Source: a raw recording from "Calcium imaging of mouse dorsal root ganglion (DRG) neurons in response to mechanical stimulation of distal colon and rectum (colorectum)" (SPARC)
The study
The authors remove mouse colorectum with its spinal nerves and dorsal root ganglia (DRGs), keep them in warm Krebs solution, and record how sensory neurons respond to mechanical and chemical stimulation of the colorectum, and where in the ganglia those neurons lie.

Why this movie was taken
It is one of many recordings, across animals, ganglia and stimuli, made to survey colorectal afferents; it was not chosen for what it shows and may be uneventful. It shows the T13 DRG of a male mouse, 17.2 weeks, saline group. VGLUT2 sensory neurons express GCaMP6f (brighter when calcium rises); only a small share of a ganglion's neurons serve the colon. The stimulus, read from the file name, is probably graded distension (steps from 15 to 60 mmHg); onset times are not recorded. Top: widefield fluorescence, reduced in size. Bottom: the same field, aligned, showing each spot's rise over baseline relative to its surroundings (black none, white 4%), lightly smoothed. It hides field-wide changes; focus shifts, movement or debris can light it up, and rings or crescents are probably dust. 175 frames over about 35 s (timing from this mouse's other recordings), one in 12 kept, so brief events can be missed. Scale not recorded.

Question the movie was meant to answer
Do any neurons in this ganglion change their calcium signal during the recording, and if so where and when?

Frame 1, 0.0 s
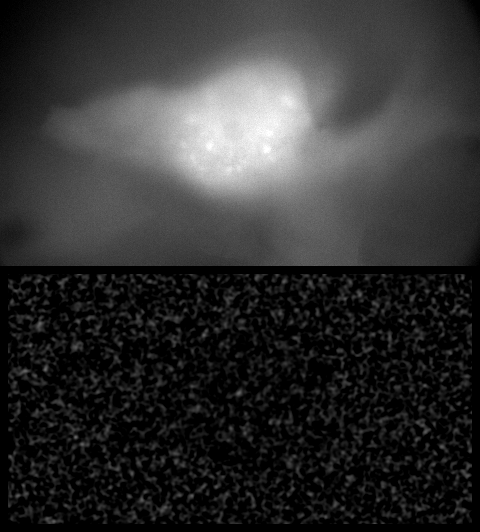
The T13 ganglion holds the cell bodies of spinal sensory neurons, each with one axon branch running to the periphery and another to the spinal cord. A small minority of these neurons probably supply the colorectum, reaching it through the splanchnic nerves. When the gut wall stretches, mechanically gated channels in their endings depolarise the terminal and trigger spikes. Spikes that invade the soma open voltage-gated calcium channels, and GCaMP6f reports the calcium that enters, so a soma should brighten roughly with its firing. Graded distension would separate low-threshold afferents, recruited at gentle pressures, from high-threshold ones that in other work respond nearer the noxious range.

At the start, the ganglion appears quiet. It forms a bright swelling that tapers into dimmer nerve or root tissue on both sides, and about a dozen VGLUT2 somata stand out, mostly in its lower half. Their steady brightness need not mean firing: they may express more GCaMP6f, rest at higher calcium, or simply lie nearer the focal plane, while deeper neurons blur into the general glow. The relative-change map shows only fine speckle, as strong outside the ganglion as within it, so no soma is distinguishably above its baseline. Whether pressure has yet been applied is unknown.

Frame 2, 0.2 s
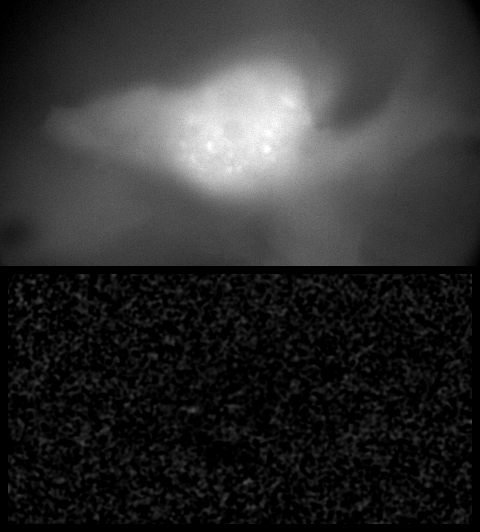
The ganglion stays quiet over this fifth of a second, with no soma showing a convincing calcium rise. The same VGLUT2 neurons stand out in its lower half, and the relative-change map is still speckle, fainter overall than before. One small spot, perhaps 1% above baseline, appears within the ganglion near the dim somata on its tapering side. It is barely stronger than the earlier flicker, so I would not call it a response unless it persists or grows. Several somata look slightly sharper or reshaped, so a tiny movement or focus change could produce such a spot without any calcium entering.

GCaMP6f is fast enough that a strong burst could begin to show within 0.2 s, but one or a few spikes in a soma under this much out-of-focus glow would probably be missed. The quiet therefore argues against strong, synchronous firing among the visible neurons, but not against sparse activity.

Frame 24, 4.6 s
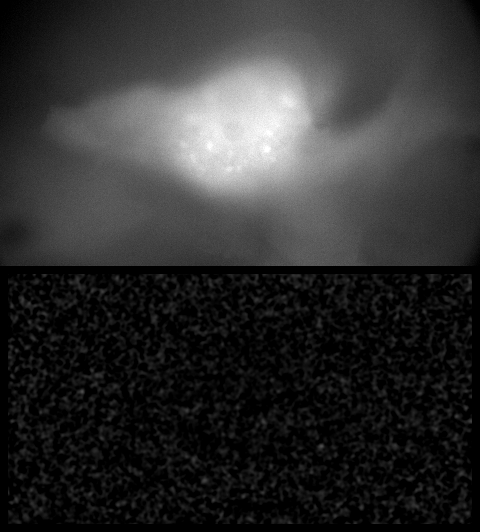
One dim neuron in the ganglion probably becomes weakly active over these four and a half seconds, while the bright VGLUT2 somata stay steady. A small round spot just beside the bright soma farther from the tapering end begins to rise at about 2 s, reaches roughly 0.8% above its surroundings by 3 s and holds there until about 4.4 s. It weakens to about half that by 4.6 s. The spot is about as wide as a soma, and the ganglion hardly moves sideways while it rises. A small burst or slow train of spikes in a blurred cell would fit; a slight change in depth is not excluded, although the bright soma next to it does not brighten.

The streak near the dim somata persists, and is thin and curved. A similar arc lies at the same place in other recordings of this ganglion, so dust on the optics is more likely than a neuron. If the colon is already being stretched, most visible neurons either do not supply it or have not reached threshold; one or two isolated spikes would still be missed.

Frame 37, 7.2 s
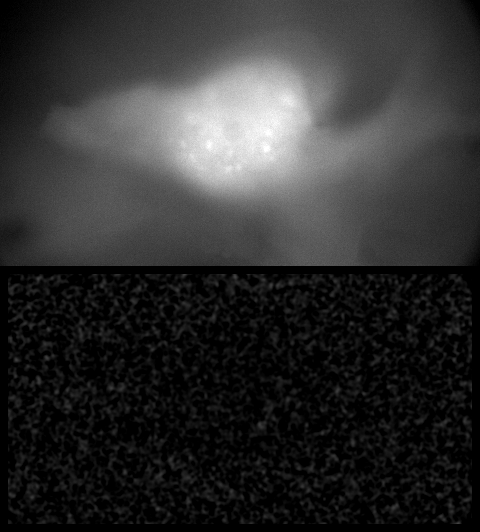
The candidate neuron beside the bright soma farther from the tapering end dims and then brightens a second time, while no other VGLUT2 soma shows a clear calcium rise. Its signal, already falling at 4.6 s, sinks to about 0.3% by 6 s, then climbs back to about 0.7% by 7.2 s. Renewed firing after a pause would do this: calcium is cleared while the cell is silent and enters again when spikes resume.

The whole ganglion shifts by about a tenth of a soma's width between 4.6 and 4.8 s. The fading could partly reflect this shift, but the second rise comes while the tissue lies steady in its new position, so sideways movement does not explain it; a small change in depth still could. Other recordings of this ganglion, under distension and under fluid flow, show a similar shift near this moment, so it may mark the stimulus pulling on the tissue. If it does, the renewed rise follows by about two seconds, but without a pressure record that is a guess. No group of somata rises together.

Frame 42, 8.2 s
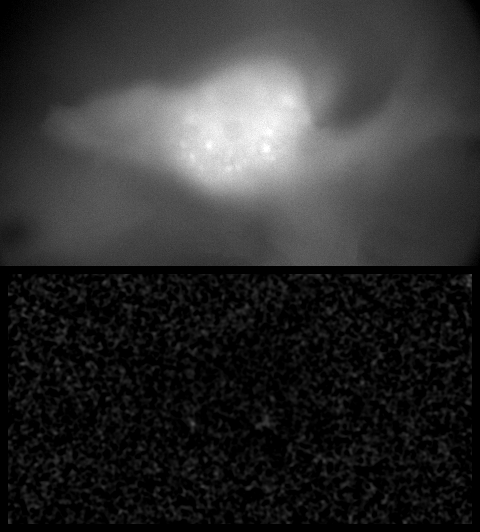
The candidate neuron beside the bright soma stays raised for most of this second, at about 0.7 to 0.8% until 7.8 s, and is slightly weaker and more diffuse by 8.2 s. It holds rather than building steadily, which suits a low rate of firing in a blurred cell better than a strong response to stretch.

A second place now stands out. One of the dimmer VGLUT2 somata toward the tapering end brightens between about 7.8 and 8.2 s, reaching roughly 0.8%, and unlike the earlier arc nearby, this signal lies on a visible cell. Two separated neurons brightening within a couple of seconds could be weak recruitment by a pressure step. However, this second soma has a sharp, contrasting outline, so a slight change in focus could also lift it without calcium entry. The two brightest somata keep nearly the same contrast against the surrounding glow, which argues against a general refocusing but not against a local one. I would leave the second soma as a possible brief response and the first as the better candidate.

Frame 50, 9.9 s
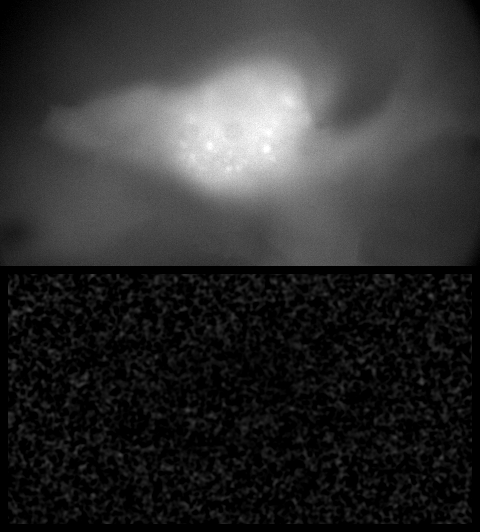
A third place now brightens: a dim neuron between the two brightest VGLUT2 somata probably begins to fire. Its signal rises from the speckle at 8.2 s to about 0.6% above its surroundings by 9.1 s and is still there at 9.9 s. It is round and about the width of a soma, and the rise comes while the ganglion lies steady. A rise in under a second followed by a held level would suit repeated spikes at a low rate, each adding calcium before the last has been cleared.

The first candidate, beside the bright soma farther from the tapering end, peaks briefly near 1% at 8.9 s and falls to about 0.4% by 9.9 s, so its activity wanes as its neighbour's begins. The soma toward the tapering end fades from its 8.2 s peak to a faint trace. Three cells changing at different times fits a single focus change poorly and fits separate weak activity better, though none is strong enough to prove firing. No onset time ties any of them to stretch.

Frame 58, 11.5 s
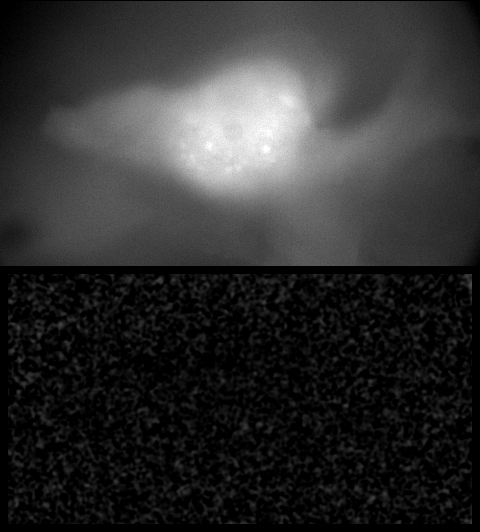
The dim neuron between the two brightest VGLUT2 somata stays raised through these 1.6 s, so the ganglion is not wholly quiet. Its signal holds near 0.5 to 0.65% above its surroundings, faint in single frames but consistent from sample to sample and stronger than at comparable places elsewhere in the ganglion. A calcium level held this long suggests continuing low-rate firing, since a single burst would be expected to decay. The earlier candidate, beside the bright soma farther from the tapering end, lingers at about 0.4 to 0.5%, and the soma toward the tapering end is fainter still.

The ganglion drifts back toward its earlier position after 9.5 s and jolts briefly near 11.3 s, but the held signal does not follow these movements. The two brightest somata also keep their contrast against the surrounding glow, so there is no clear loss of focus. No soma shows strong firing. Because the size and timing of any pressure step are unknown, this activity could be a weak response to stretch or spontaneous.

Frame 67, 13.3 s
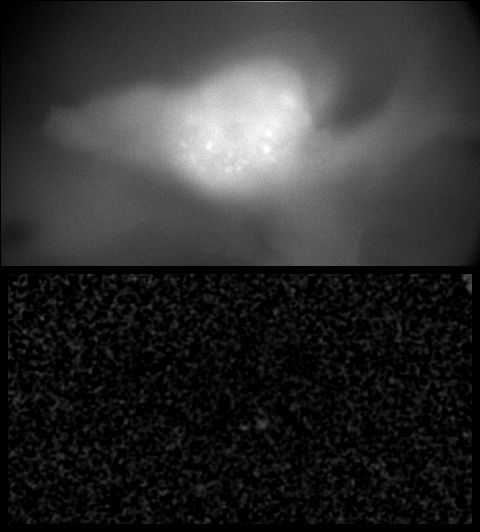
Two dim neurons in the ganglion's lower half are now raised together, the clearest calcium-like signal so far. The one beside the bright soma farther from the tapering end climbs from about 0.5% to just over 1% above its surroundings between 11.5 and 12.7 s and is slightly lower by 13.3 s. Its partner between the two brightest somata was already raised; it gains only a little, to about 0.9% near 12.2 s, and then settles near 0.75%. The pair therefore overlap rather than start together, which argues against a single shared trigger. The soma toward the tapering end also flickers up near 11.9 s and is gone by 12.5 s.

Both spots are round and soma-sized, with no matching dark side such as a sideways shift would leave, and the tissue is steady while the first one climbs. The brightest somata hold their contrast within a few percent, whereas the first candidate gains about a third in its own faint contrast. Firing is therefore somewhat likelier than refocusing, although a small, local change in depth remains possible. Even real firing cannot be tied to stretch without a stimulus time.

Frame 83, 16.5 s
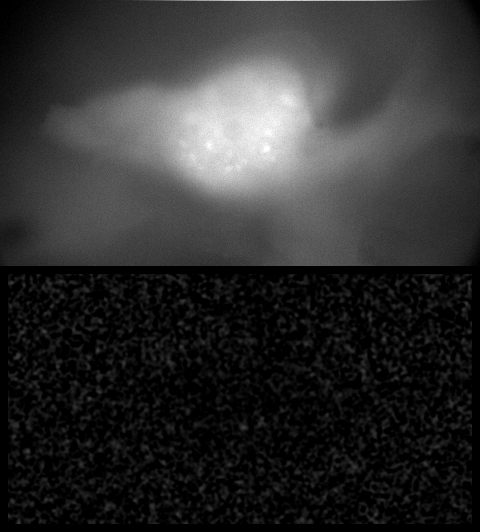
Both candidate neurons stay raised through these three seconds, so the signal now looks sustained rather than a brief burst. The one beside the bright soma farther from the tapering end drops from about 0.9% to 0.7% by 13.9 s and then levels off near 0.6%. Its partner between the two brightest somata holds near 0.75% until about 15 s and is still about 0.6% at 16.5 s. Individual frames look patchier than this because each spot is close to the speckle.

After a single burst, GCaMP6f fluorescence should keep falling as calcium is pumped out and buffered. A plateau instead suggests continued low-rate firing, or a slow change in resting calcium. In the first neuron, an early drop onto a plateau would also suit an afferent that adapts partly while a stimulus is held, but no pressure record supports that reading. A slow change in depth could also hold both spots up, although the brightest somata do not change with them. No other VGLUT2 soma joins in, so any recruitment among the visible neurons is small.

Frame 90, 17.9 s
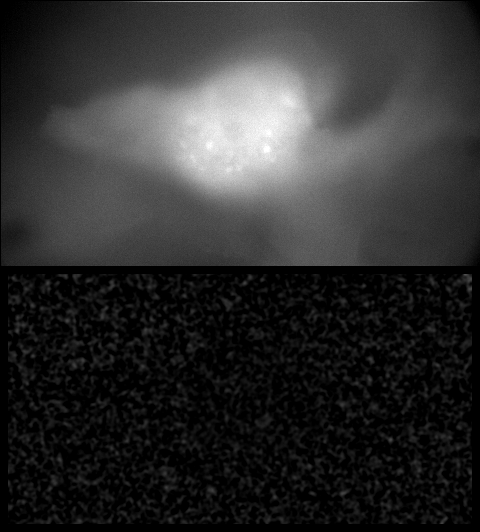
The dim neuron between the two brightest VGLUT2 somata loses its signal, while its neighbour stays raised. The falling signal drops from about 0.6% at 16.3 s to 0.2% at 17.1 s and is in the speckle by 17.5 s. If this cell was firing, it probably stopped abruptly and cleared its calcium within about a second, which is fast but possible for GCaMP6f after weak firing. The candidate beside the bright soma farther from the tapering end holds at about 0.5 to 0.6% over the same time.

The ganglion also shifts by a small fraction of a soma's width between about 16.3 and 17.7 s, overlapping the fall. The movement may therefore have exaggerated how sudden it was, yet the neighbouring neuron, carried by the same movement, hardly changes. Different time courses in two nearby cells fit separate activity better than one shared movement, without proving it. No other soma rises, and whether the colon is being distended remains unknown.

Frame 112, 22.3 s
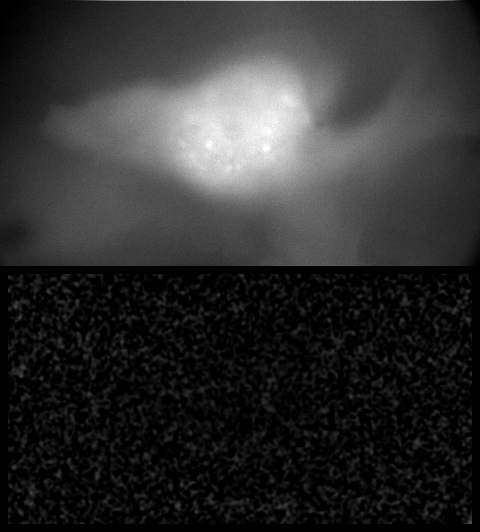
The candidate neuron beside the bright soma farther from the tapering end slowly returns to baseline, leaving the ganglion quiet by the end of these four and a half seconds. Its signal declines from about 0.5% at 17.9 s to 0.3% near 20 s and reaches the speckle by about 21.5 s. Such a gradual decline suits firing that slows before it stops, since clearance of calcium after a brief burst would normally be quicker; slow focus drift could look similar.

The neuron between the two brightest somata does not recover when the ganglion moves back to its earlier position near 18 s. It instead dims further, a little below its level at the start of the recording. Movement alone therefore does not account for its loss of signal. The change map shows only increases, so this dip appears there simply as nothing. No other VGLUT2 soma rises. The ganglion gives no sign of stepwise recruitment, and the quiet cannot show whether pressure is being applied.

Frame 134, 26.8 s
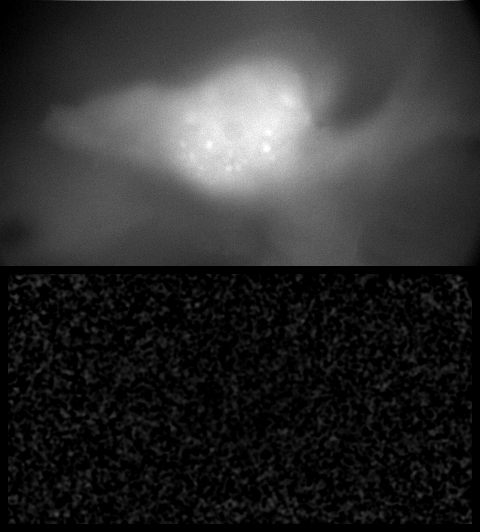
The ganglion is quiet through these four and a half seconds, with no VGLUT2 soma showing a calcium rise that holds. Both candidate neurons lie at the low end of their range: the one beside the bright soma farther from the tapering end has settled back to about its starting level, and the one between the two brightest somata stays slightly below its own. A faint flicker at the second near 25 s is no stronger than flicker elsewhere. If these cells were firing earlier, they have probably now fallen silent and cleared their calcium.

The tissue jitters slightly throughout this period, yet neither site lights up. Jitter of this kind is therefore not enough by itself to produce the earlier signals, which modestly favours calcium entry over sideways movement. If pressure were being stepped upward now, these two cells would be poor candidates for stretch-sensitive afferents, since in other work such neurons respond at each step above threshold (PMC6513768). Sparse spikes, or firing in deep, blurred neurons, could still go unseen.

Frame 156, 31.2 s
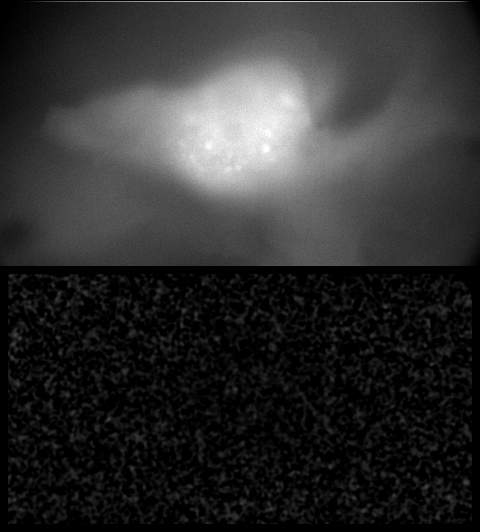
The dim neuron between the two brightest VGLUT2 somata brightens again near the end of this interval, so its earlier activity was not a single episode. Its signal leaves the speckle at about 28.8 s, climbs to roughly 0.7% above its surroundings by 30.4 s and falls to about 0.4% by 31.2 s. The spot has the same place, width and roundness as before. A rise over about a second and a half, slower than the earlier one, would suit gradually renewed firing. The neuron beside the bright soma farther from the tapering end stays at baseline, so the two do not act as a fixed pair.

The ganglion shifts a little near 29 to 31 s, but this cell's changes through the recording follow its movement very poorly, and the brightest somata do not alter with it. Slow spontaneous activity and a response to changing pressure both remain possible, as does a slow local change in depth. No strong, sustained recruitment appears among the other visible neurons, though colonic afferents could lie outside this focal plane.

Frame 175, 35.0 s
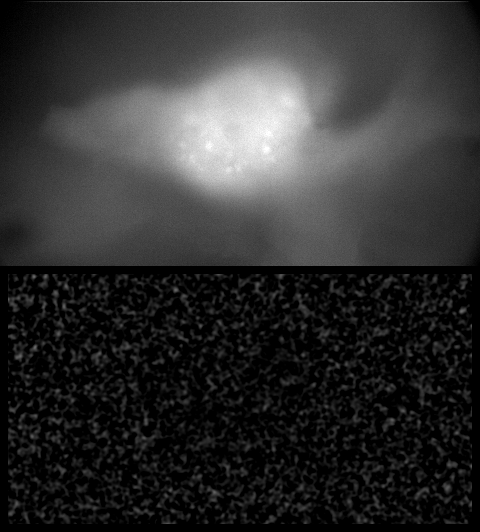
The ganglion ends the recording with one dim neuron subsiding unevenly and no strong response anywhere. The cell between the two brightest VGLUT2 somata falters near 0.3 to 0.5% above its surroundings from 31.2 to about 34 s and sinks into the speckle by 34.8 s, as weak, irregular firing coming to an end might look. Its neighbour beside the bright soma farther from the tapering end stays at baseline. The stronger speckle at 35.0 s is as marked outside the ganglion as within it, like the first frame, and is probably smoothing with fewer frames to average, not firing.

Across the 35 s, these two soma-sized sites are the ganglion's best candidates. The first rose near 3 to 4.4 s, 7 to 9 s and 12 to 13 s before fading by 21 s; the second was raised from about 9 to 17 s and again near 30 s. Their separate time courses and poor match to movement favour weak activity in two blurred neurons, while a local change in depth is not excluded. Neither can be tied to distension, and any other colonic afferents here may be unstimulated, below threshold or too deep to resolve.

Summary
The T13 ganglion houses sensory somata, a few of whose axons probably reach the colorectum through the splanchnic nerves. Stretch would open mechanically gated channels in their endings, and spikes invading the soma would admit calcium that GCaMP6f reports. About a dozen VGLUT2 somata stand out and stay nearly constant. Two dimmer, soma-sized sites between and beside the two brightest somata do change. The first, beside the bright soma farther from the tapering end, rises to about 0.8% at 3 to 4.4 s, dips, rises again at 6.6 to 9.1 s, peaks just over 1% at 12.7 s, and fades by about 21 s. The second, between the two brightest somata, rises by 9.1 s, holds at 0.5 to 0.9% until 16.7 s, drops out by 17.5 s, and returns to about 0.7% near 30.4 s before subsiding. A soma toward the tapering end brightens briefly near 8.2 and 11.9 s. No neuron responds strongly.

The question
Probably yes, but weakly: two dim neurons in the lower half of the ganglion change, at the times above. Both changes exceed those at comparable places in the ganglion, are round and soma-sized, lack the bright-and-dark pairing of a sideways shift, and follow the ganglion's movement poorly. The bright somata alter by only a few percent of their own contrast while these sites alter by half or more, so a general focus change is unlikely; a local change in depth is not excluded. Both stay well below the 3% rise within 200 ms that a similar study used to mark calcium transients (PMC6513768), and below a neuron in another distension recording of this ganglion at a different focus, which reached about 3% and took over ten seconds to fade. Neither episode can be tied to distension. Deep neurons and isolated spikes could be missed.

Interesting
1. The first site rose three times, peaking about five and then four seconds apart. In similar work distension was applied in 5 s steps (PMC6513768), so stepwise drive is conceivable, but the first rise precedes the ganglion's small shift at 4.6 s, which may mark stimulus onset. Spontaneous firing or gut contractions fit as well. It stayed flat in a fluid-flow recording at the same focus. Confidence: low to moderate. Test: record every frame with colonic pressure and focus tracking, then block spikes or cut the peripheral nerve.

2. The second site overlapped with the first but kept its own time course, so a shared trigger is not needed. Coupling through satellite glia is an unlikely link in a mouse this young: none of 148 dye-filled neurons in ganglia from 3-month-old mice was coupled, although coupling appeared from 8 months (PMC9916822). The second site also varied slowly in the fluid-flow recording, which argues against a signal specific to distension. Confidence: moderate for independence, low for cause. Test: optical sectioning with repeated stimuli and unstimulated controls.

3. A few somata stayed brighter than their neighbours without any convincing rise. They may express more GCaMP6f, hold higher resting calcium or lie shallower. Confidence: high for the difference, low for its cause. Test: depth imaging, a calcium-insensitive reference, and calcium saturation with ionophore; KCl would check excitability.

